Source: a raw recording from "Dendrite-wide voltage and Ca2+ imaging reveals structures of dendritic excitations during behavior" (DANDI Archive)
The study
The authors image voltage and calcium simultaneously across dendritic trees in mouse hippocampus, through an implanted prism giving a side view, to ask how electrical excitations and calcium signals are organised during behaviour. AAV delivers Voltron2 (voltage, loaded with JF608 dye) and GCaMP8m (calcium).

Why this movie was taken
It is one raw recording of several from different mice, not chosen for its content. It shows one or a few labelled CA2 neurons in a 112-day-old male C57BL/6J mouse, with cell bodies where in view. Only GCaMP8m is shown (488 nm excitation, brighter as calcium rises); the 1 kHz voltage channel is not. Spinning-disk one-photon imaging. Top: fluorescence, fixed contrast, gamma 0.7. Bottom: same field as dF/F against each pixel's 30th percentile in the clip, -2% (black) to +64% (white), slow fading divided out, lightly smoothed, dim pixels damped. 200 frames, 12 raw frames averaged in each, about 0.29 s apart, 0 to 57.52 s of clip time; faster events are blurred. Rigid motion correction; leftover motion can outline edges and specks. Scale not recorded; view may be rotated or mirrored. No usable behaviour or reward times.

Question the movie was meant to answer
Does calcium change in the labelled cells during this minute, and if so when, where and how far along the processes?

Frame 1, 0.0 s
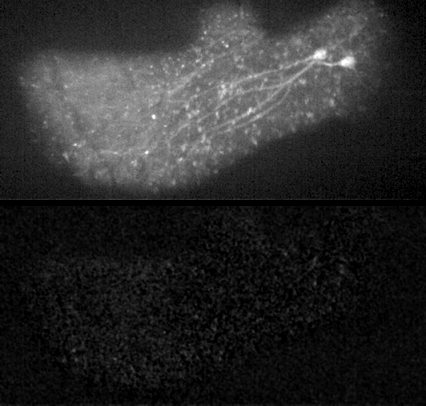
Two CA2 pyramidal neurons lie side by side in this living hippocampus. Their bright cell bodies send long dendrites the same way, branching into several nearly parallel processes that thin with distance. These are probably apical trees crossing stratum radiatum toward stratum lacunosum-moleculare, where CA2 cells are known to receive Schaffer-type CA3 input proximally and strong entorhinal input distally. The two trees overlap, so not every branch can be assigned to one soma. The scattered puncta may be bits of out-of-plane labelled processes or autofluorescent material.

In pyramidal neurons generally, somatic spikes travel back into the dendrites and open voltage-gated calcium channels, while NMDA receptors and local dendritic spikes can admit calcium in single branches. GCaMP8m reports the resulting calcium, so the movie tests whether a rise stays at the soma, stops partway or fills the tree. Calcium alone will not show where a spike began.

Both cells are now near rest. Their somata and dendrites are visible through resting GCaMP fluorescence and filling, yet dF/F shows no branch clearly lit, only speckle with a faint trace near the somata and one proximal dendrite. That trace could be slight residual calcium or leftover motion, so I would not call it an event.

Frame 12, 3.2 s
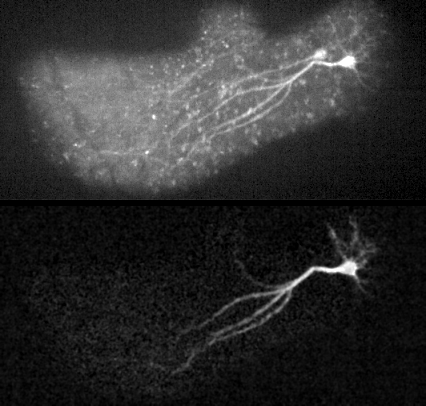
The cell farther from the dendritic field has just fired strongly, probably a burst of spikes, flooding its soma and much of its tree with calcium. It was near baseline until 2.9 s; by 3.2 s its soma, apical trunk, several daughter branches, a faint oblique and short basal dendrites on the opposite side all glow. Spikes invading in both directions and opening voltage-gated channels would explain this, although a dendritic start is not excluded at this frame rate. The dF/F weakens outward and fades toward the distal tips, perhaps because spikes attenuate, though thin processes over out-of-focus background also look weaker.

A third cell, hardly visible at rest, fired first. Its dim soma, lying beyond the neighbour, and one long dendrite lit at 0.6 s and peaked at 0.9 s; the dendrite had nearly cleared by 1.2 s while the soma lingered, as expected from its lower surface-to-volume ratio. The neighbour itself has stayed dark throughout. These separate events let the trees be told apart: the kinked trunk passing the neighbour's soma belongs to the far cell, and the third cell's dendrite runs clear of the neighbour's.

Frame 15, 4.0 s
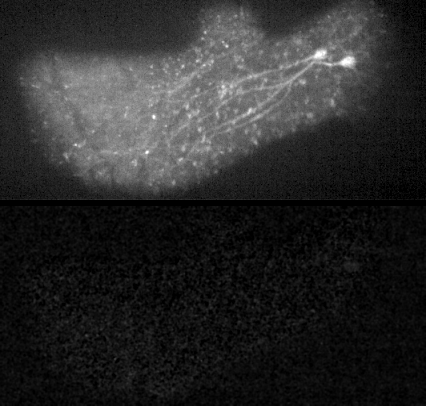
The far cell has pumped most of its calcium back out, and its burst is over. One frame after the peak, at 3.5 s, GCaMP8m shows only a weak residue in the soma, the kinked trunk and the first part of its daughter branches. By 3.8 s the trunk is barely visible, and now only a trace remains in the soma. A fall this steep suggests that calcium entry stopped at about 3.2 s, with no sustained plateau. Buffers, membrane pumps and exchangers, and uptake into the ER would then clear the calcium, as in other pyramidal cells. The thin branches vanish before the trunk and soma, which fits their higher surface-to-volume ratio, although they also began with a weaker signal and so reach the noise sooner.

A thin process near the basal dendrites stays faintly lit at 3.5 and 3.8 s. Its course does not clearly match theirs, so it may belong to another, mostly unseen cell. The neighbour shows no event of its own.

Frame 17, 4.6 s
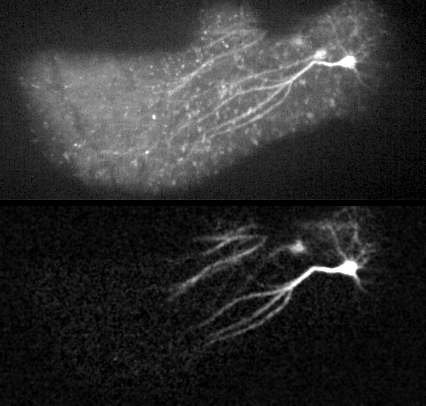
The far cell has fired again within about a second of its last burst, this time for longer. Calcium fills its soma, kinked trunk, three daughter branches and basal dendrites by 4.3 s, then climbs further until soma and trunk saturate the dF/F display at 4.6 s. That continued rise points to repeated spiking or a prolonged depolarisation still admitting calcium. Both arbors rise together, so no starting point can be resolved, and the signal again fades before the distal field.

Other cells join at 4.6 s. The third cell's dim soma lights with a short process, as it did at 0.9 s, when the far cell was quiet. Several nearly parallel dendrites entering from the tissue edge light too, with a diffuse glow on the far side of the dark notch. These may be the apical and basal arbors of one or more cells whose somata are hidden there. Shared input or a network event could explain the near-coincidence, but chance cannot be excluded from one occurrence. The neighbour remains quiet, so any such drive is selective.

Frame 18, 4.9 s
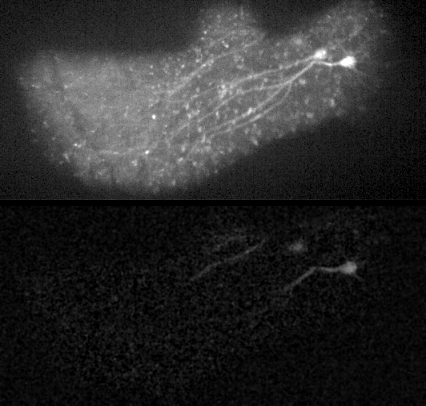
The far cell's second burst has ended, and it has already cleared most of the calcium. Within one frame, its soma and kinked trunk fall from display saturation to a modest glow that now stops near the trunk's branch point. The three daughter branches sink to noise, and only a stub of basal dendrite remains. So the longer discharge did not become a sustained plateau: strong calcium entry probably stopped around 4.6 s or just after. As after the first burst, the thick compartments hold signal longest, as expected from their lower surface-to-volume ratio and stronger starting signal.

The other participants decay too: the dim soma keeps a weak residue without its process, and one long dendrite from the tissue edge outlasts its fainter companions. Their joint decline fits a brief shared drive, but adds little proof, since brief events starting together would fade together anyway. The neighbour still shows no rise.

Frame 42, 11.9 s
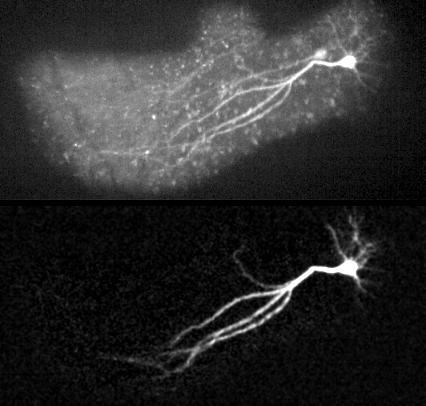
The far cell is now in its strongest discharge so far, with calcium filling nearly its whole visible tree. Before this it fired a third burst straight after the second: soma and daughters climbed again at 5.2 s and by 5.5 s matched the earlier peak, with basal arbor and oblique lit. The third cell fired at the same moment, and the tissue-edge dendrites followed weakly at 5.8 s. A smaller event at 6.9-7.2 s lit the soma, trunk and first stretch of the daughters. After quiet from 7.8 to 9.5 s, another moderate burst peaked at 10.4 s, reaching the daughters' middle stretch.

The present discharge builds over two frames, lighting soma, trunk and daughters at 11.6 s. By 11.9 s soma and trunk saturate the dF/F display, the basal arbor and a curving oblique are clear, and the daughters glow into the distal field, faintly at the tuft. The distal branches can therefore report calcium, so their earlier weakness was not simply an optical limit. A long burst or complex spike, perhaps with dendritic calcium spikes, could explain this reach. The neighbour, third cell and edge dendrites are dark now.

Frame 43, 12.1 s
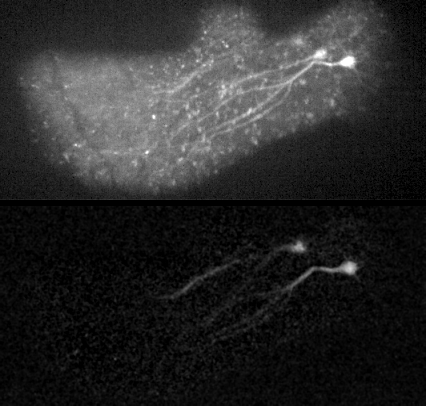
The far cell's discharge has ended, and within one frame it has cleared calcium from its distal branches, curving oblique and most of its basal arbor. Its soma and kinked trunk remain clearly lit, with faint traces in the daughter branches, so even this far-reaching event leaves no sustained dendritic plateau.

As it decays, the third cell fires, lighting its dim soma, a short process and the long dendrite that rose with it at 0.9 s. A gap separates soma from outer dendrite, but the repeated pairing suggests one cell whose dendrite dips out of focus between. Its events at 4.6, 5.5 and now 12.1 s each came one frame after the far cell had become active, which would fit loosely common drive, such as a population burst. Against this, the third cell fired at 0.9 s with the far cell quiet, and the far cell's events at 3.2, 7.2 and 10.4 s drew no response from it. So the link is at most loose, and nothing here shows that one cell excites another. The neighbour is still silent.

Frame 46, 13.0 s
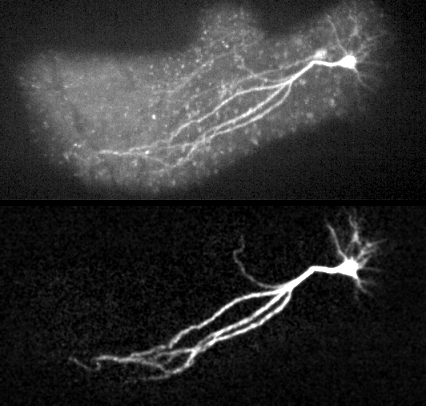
The far cell has entered its largest discharge yet, now flooding calcium through its soma, daughter branches and distal tuft. Its previous event had decayed to a faint soma and trunk residue by 12.4 s. At 12.7 s it rose weakly in the soma, trunk and daughter branches, either from a few spikes or from the start of this discharge; by 13.0 s stretches of the daughters saturate dF/F as the soma does. The curving oblique and a many-branched basal arbor also light, though less strongly. The tuft, which gained only about 4% dF/F at 11.9 s, now gains over 20%.

Such strong distal entry suggests regenerative dendritic calcium or NMDA spikes joined to a somatic burst, as in complex spikes or plateaus of other hippocampal pyramidal cells. A long train of back-propagating spikes remains possible, and the saturated display hides gradients.

The third cell has faded and no other cell joins, so this discharge looks cell-specific and weakens the case for consistent shared drive.

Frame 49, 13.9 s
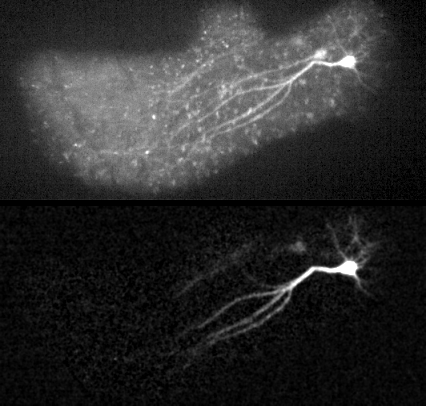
The far cell is recovering more slowly from this discharge than from the earlier ones. Its distal tuft, three daughters and basal arbor stay lit at 13.3 s and dim further by 13.6 s; by 13.9 s the tuft is near noise and the daughters are weak, while soma and trunk still saturate dF/F. After 11.9 s the daughters lost about three quarters of their signal in one frame; now, from a peak only about a third higher, they need three frames to lose two thirds. Continued spiking at a declining rate would explain this well, especially near the soma, where saturation hides the time course. A larger load could add to it by slowing clearance, through filled buffers, busy pumps or GCaMP8m near saturation. The oblique and tips again fade early.

At 13.9 s the third cell brightens, with a diffuse band of roughly parallel dendrites beyond it. Four of its events have now overlapped the far cell's activity, but this one comes about 0.9 s after that cell's peak, arguing against a fixed delay and leaving loose shared drive or chance. The neighbour remains quiet.

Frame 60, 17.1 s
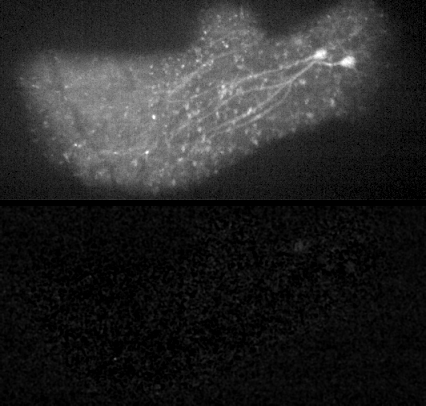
The far cell has gone on firing after its big discharge and only now returns near rest. By 14.5-14.7 s its daughters and basal arbor had cleared and its trunk had fallen from saturation to a modest glow. It then fired two fresh bursts, at 15.3 s and 16.2 s. Each relit the soma, trunk, basal dendrites and the three daughters to mid-field, without oblique or tuft, and each was largely gone from the branches one frame later. Calcium can thus be admitted again before the soma has emptied, in bursts that invade part of the tree, before a bare somatic trace now.

The third cell peaks at 14.2 s and fires again at 16.2 s, lighting its long dendrite in the same frame as the far cell. Its slight glow at 16.8-17.1 s is weak. The tissue-edge dendrites light faintly at 14.7 s, when neither cell is rising.

The neighbour breaks its silence at 14.5 s, with a faint rise in its soma, trunk and probably a basal process, still present at 14.7 s and gone by 15.0 s. Its small size suggests only a few spikes.

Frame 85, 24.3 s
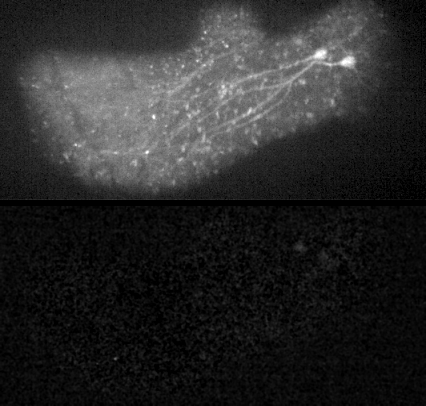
The far cell and the third cell have both fired repeatedly, sometimes together and sometimes apart. At 18.2 s a strong discharge saturates dF/F in the far cell's soma and trunk and fills its basal arbor, oblique and three daughters, yet fades before the distal tuft reached at 13.0 s. Distal entry therefore varies between strong somatic events, perhaps with burst length or coincident tuft input. Weaker bursts follow at 19.4 and 19.9 s, and a strong one at 22.5 s lights the basal arbor and daughters and has mostly cleared by 22.8 s.

The third cell fires about once a second: with the far cell at 17.3 and 19.9 s, after it at 18.8 s, and while it is quiet or decaying at 20.5, 21.1, 22.0, 23.1 and 24.0 s. At 23.1 s its dendrite runs almost continuously to its soma, which confirms one cell.

The tissue-edge dendrites light at 18.5, 22.5 and 23.7 s, each time with the diffuse glow across the notch, as expected of one hidden cell or a tight group. The neighbour shows no clear event. By 24.3 s all are near rest.

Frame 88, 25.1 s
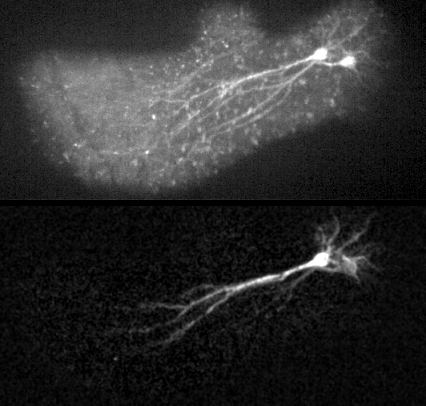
The neighbour has fired its first strong discharge of the clip, so its long quiet reflected little firing rather than a failing reporter or an unhealthy cell. It was dark at 24.9 s; one frame later its soma and thick trunk saturate dF/F. Calcium also fills its basal arbor and the branches into which the trunk divides, weakening toward their tips. A burst of back-propagating spikes, perhaps with dendritic calcium spikes, is likely, though soma and tree rise within one frame and the origin stays unresolved.

The far cell led this time: at 24.9 s a weak event lit its soma, kinked trunk and first daughters. Its soma is now somewhat brighter, with faint daughters, so it probably kept spiking, although scattered light from the neighbour may add to it. Shared input or excitation between them could explain the short lag; so could chance. The neighbour's basal dendrites spread beside the far soma, so I cannot assign every basal process there.

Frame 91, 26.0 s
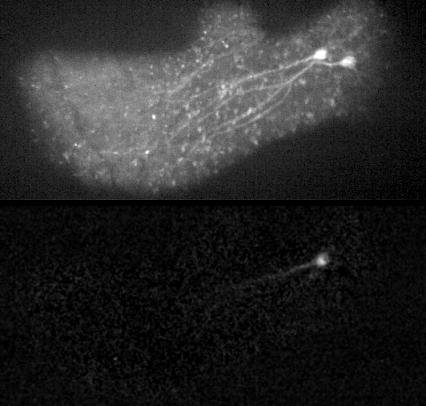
The neighbour has ended its discharge and is clearing calcium from the branches back toward the soma. At 25.4 s its soma and proximal trunk are brighter than at 25.1 s, while its outer branches have already weakened. Spiking therefore probably continued briefly, with less calcium reaching the distal dendrites, although slower somatic clearance would also favour this pattern. By 25.7 s the basal arbor and apical branches have nearly vanished, and now only a modest somatic signal and faint trunk remain, so there is no sustained dendritic plateau.

The far cell stopped sooner: by 25.4 s its daughters are dark and its soma has lost about half its signal, while the neighbour's soma is still at full strength. Scattered light from the neighbour should not have fallen then, so at least half of the far soma's glow at 25.1 s was real calcium. Basal processes still lit at 25.4 s, including one reaching past the far soma, probably belong to the neighbour. The two discharges overlapped but ended separately, so any shared drive did not fix their duration.

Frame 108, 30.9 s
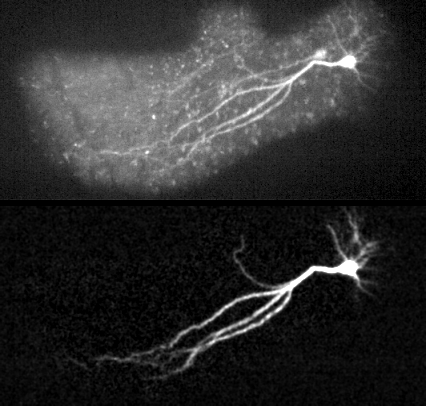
The far cell has just produced another tree-wide discharge, its first tuft-reaching event since 13.0 s. A moderate burst at 26.9-27.2 s lit its soma, trunk and daughters to mid-field. At 28.0-28.3 s it fired strongly, filling its basal arbor and three daughters but fading before the tuft, then returned to baseline by 29.5 s and stayed quiet until 30.3 s. At 30.6 s soma, trunk and daughters rose moderately. Now all three daughters are bright far into the distal field, fine tuft branches light, though less than at 13.0 s, and the oblique and basal arbor stand out. Reaching the tuft thus needs no residue from earlier firing. A complex spike with regenerative dendritic entry fits, though a long spike train remains possible.

The third cell fired with the far cell at 27.2 s, and again at 28.6 s as that cell's burst decayed; it is dark now. The neighbour shows no new event. The tissue-edge dendrites lit at 27.7 s, with the diffuse glow across the notch, and a separate band at 29.2 s. The far cell was nearly dark both times, so these probably belong to unseen cells firing independently.

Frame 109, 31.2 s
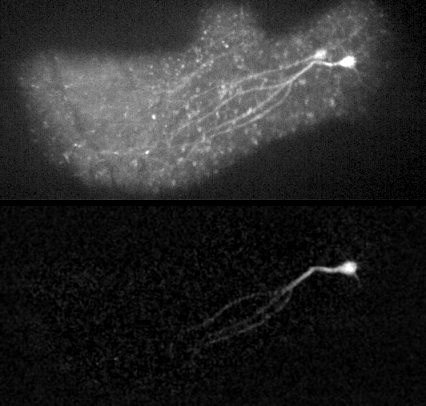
The far cell's discharge has ended, and it has cleared most of its dendritic calcium within one frame. The tuft and curving oblique are back in the noise, only a stub of basal dendrite remains, and the three daughter branches have sunk from near saturation to faint traces. The soma is still bright, with the signal grading down along the kinked trunk, so again the thick compartments hold calcium longest.

This speed contrasts with the 13.0 s discharge, which reached the tuft too but left it lit for two more frames. Reaching the whole tree therefore does not by itself mean slow recovery. The earlier event probably admitted calcium for longer or loaded the cell more heavily, whereas this one looks like a brief complex spike or short burst without a lasting plateau. Saturated peaks prevent comparing the loads directly.

The neighbour and the dim soma stay dark, so no other visible cell followed this discharge.

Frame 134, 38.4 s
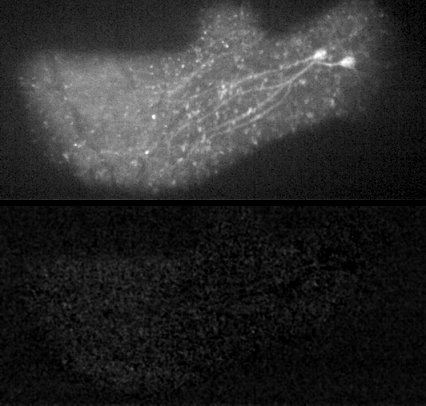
The far cell fired twice more and then fell into the quietest stretch of the clip so far. At 31.5 s, one frame after clearing its branches, it discharged again: soma and trunk saturate, the basal arbor and oblique light, and calcium returns along all three daughters into the tuft, which is dim by 31.8 s. A third burst at 32.4 s lights soma, trunk and daughters only to mid-field. Three discharges within about 1.5 s thus differ in reach, so burst-to-burst change in distal entry is fast. The third cell fires with the second, lighting soma and dendrite at 31.5-31.8 s, again consistent with loose shared drive or chance.

By 33.5 s the far cell keeps only a somatic trace. A faint rise in the third cell and the tissue-edge dendrites at 33.8 s is the last event; no frame from then to 38.4 s shows another discharge in any of these cells, which suggests broadly reduced drive. Both bright somata sit about 1% below baseline. That is weak evidence of lower calcium, because so quiet a stretch largely sets the baseline, and a diffuse rise of several percent in the distal field points to a small focus shift or slow background change.

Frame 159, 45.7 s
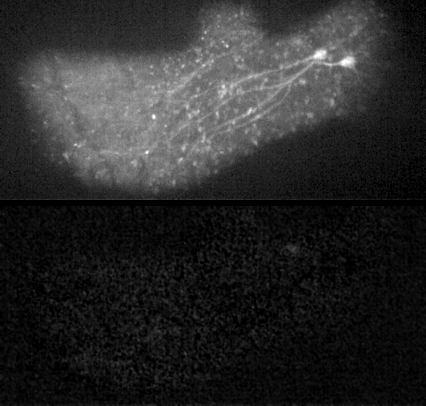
The far cell and its neighbour have stayed silent, extending the lull that began after about 33 s to roughly 12 s. No frame shows a calcium event in either soma, trunk or tree, and both somata sit at or slightly below their dF/F baseline. A few isolated spikes could stay under the noise, but no burst has occurred. The tissue-edge dendrites are silent too. So many cells going quiet together suggests weaker excitatory input, stronger inhibition or a change in brain state; nothing here separates these. Resting fluorescence and shape are preserved, so damage is an unlikely cause.

The third cell is the exception, though it too is far less active than before. At 43.9 s, after about 10 s without an event, it lights its soma and long dendrite for a single frame, probably a short burst, and is back at baseline by 44.5 s. The faint somatic glow now, without a lit dendrite, could reflect a few spikes. The lull is therefore deep but not absolute, and this cell can again be active without the far cell. Its clear response also argues that lost focus does not explain the others' silence.

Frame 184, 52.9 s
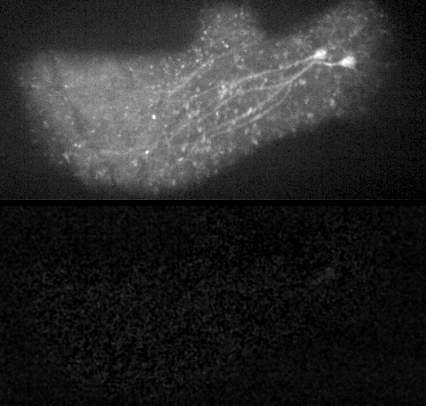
The third cell has fired strongly again while the two bright cells stayed silent. It was dark until 48.8 s. By 49.1 s calcium fills its soma, short processes around it and one long dendrite into mid-field, probably through a burst of back-propagating spikes. With every other tree dark, the dendrite traces back to that soma alone, as it did at 0.9 s. Its middle is fainter than its outer stretch, probably because it dips out of focus. The dendrite has mostly cleared one frame later and the soma by 50.0 s, so there was no long plateau.

The far cell and neighbour sit at or just below baseline in every frame, extending their lull to about 19 s, and the tissue-edge dendrites also stay dark. The third cell has fired clearly only twice in this time, against roughly once every two seconds before, so whatever quiets the bright cells probably reduces its firing too without abolishing it. The faint, diffuse patch now beside the kinked trunk matches neither soma and is near noise; at most it suggests weak activity in an out-of-focus cell.

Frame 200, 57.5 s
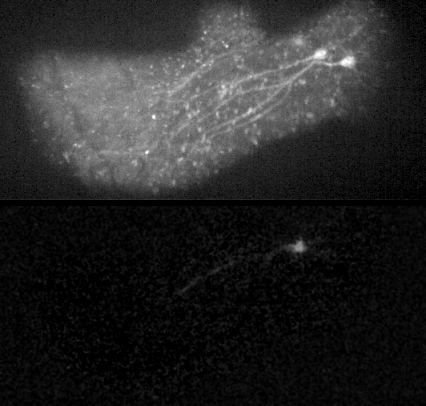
The far cell has ended its roughly 20 s lull and returned to firing in bursts of graded strength. At 53.8 s calcium fills its soma, kinked trunk, three daughters and basal arbor; by 54.3 s it is nearly cleared. A second burst builds from 54.9 to 55.5 s, spreading from soma and proximal branches to mid-daughters and basal dendrites. At 56.1 s soma and trunk saturate in places and the daughters light farther out, with a faint oblique, but the tuft stays dark. Rapid recovery of strong responses shows that reporter and cell stayed healthy, so renewed drive or reduced inhibition probably ended the lull.

The third cell resumes as well, lighting soma and dendrite at 55.5-55.8 s alongside the far cell, then at 56.7 s and again now, when that cell is quiet. The tissue-edge dendrites and the glow across the notch return at 56.9 s. Several cells leaving the lull within about 3 s favours a shared change of state, though the individual bursts still do not coincide reliably. The neighbour stays silent. A faint patch again appears near the trunk at 54.3 s with a hint of a process, slightly favouring an out-of-focus cell.

Across this minute, calcium changes are thus mostly brief and individually timed, ranging from soma and trunk to the whole visible tree.

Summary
CA2 pyramidal neurons carry excitation between soma and dendrites, and GCaMP8m reports the calcium this admits, probably through voltage-gated channels and perhaps NMDA receptors. The far cell is the most active, with some twenty events. It fired runs of bursts at 3.2, 4.3–4.6 and 5.2–5.5 s, then more strongly at 11.9 s, when calcium filled the soma, kinked trunk, three daughter branches, oblique and basal arbor and faintly reached the tuft. It reached its distal tuft clearly at 13.0, 30.9 and 31.5 s, but other strong events, such as 18.2 and 28.0–28.3 s, faded before it. Calcium usually left thin branches within a frame or two and lasted longest in soma and trunk (31.2 s), as expected from surface-to-volume ratio; recovery after 13.0 s was slower. The neighbour had one small event at 14.5 s and one strong discharge at 25.1–25.4 s. A dim third cell fired about as often as the far cell, from 0.9 s to 57.5 s. Dendrites at the tissue edge lit repeatedly (for example 4.6, 18.5, 22.5, 23.7, 27.7 and 56.9 s) together with a glow across the dark notch, probably one or more hidden cells. From about 33 to 53 s the two bright cells and the edge dendrites were silent apart from a trace at 33.8 s at the edge, and the third cell fired clearly only at 43.9 and 49.1 s; the far cell resumed by 53.8 s.

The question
Yes: calcium changes repeatedly, mostly in brief events, each cell on its own timing. The far cell's reach ranges from soma and proximal branches (7.2, 55.2 s) through mid and outer branches (18.2, 56.1 s) to the tuft (13.0, 30.9, 31.5 s). The neighbour fills its basal and apical branches at 25.1 s, weakening toward the tips; the third cell lights its soma and one long dendrite into mid-field (0.9, 43.9, 49.1 s). The movie answers whether and when clearly, and where and how far only partly. Dim tips may hide in background, overlapping branches limit assignment, and saturation hides gradients. I saw no convincing single-branch event in the far cell, but 0.29 s averaging could miss one and cannot show where excitation began.

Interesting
1. Tuft calcium varies between strong somatic events, even between bursts a second apart (31.5 and 32.4 s). Recovery varies too: tuft and daughters stayed lit for about two frames after 13.0 s but cleared within one after 30.9 s, although the daughters' peaks were similar and the tuft's was smaller. Burst length or coincident entorhinal input, which drives CA2 distal dendrites strongly in slices [PMC4270080], might gate entry. The variation is fairly certain, the cause is not. The simultaneous voltage recording could compare spike number and plateau duration; silencing entorhinal input would test the gate.

2. The 20 s lull was shared: both bright cells and the edge dendrites fell silent, and the third cell's events became rare, before several cells resumed within about 3 s. This suggests a change in network state, loss of drive or added inhibition, with moderate confidence; preserved sharpness and the third cell's clear events make lost focus unlikely. The neighbour was seldom active, so its silence alone means little. Slightly negative dF/F is weak evidence for cleared residual calcium, because a 30th-percentile baseline places the quietest frames below zero anyway. Voltage, with behaviour or field potential, could separate the causes.

3. The third cell often lit during or after far-cell activity (4.6, 5.5, 12.1, 16.2, 19.9, 27.2, 31.5, 55.5 s), but also alone (0.9, 21.1, 23.1, 43.9, 49.1 s). Comparing their rises from about 2 to 33 s gives a link barely above what shifting one record in time produces, so burst-by-burst shared drive has low confidence; a common slow state is better supported. Longer recordings would test it.

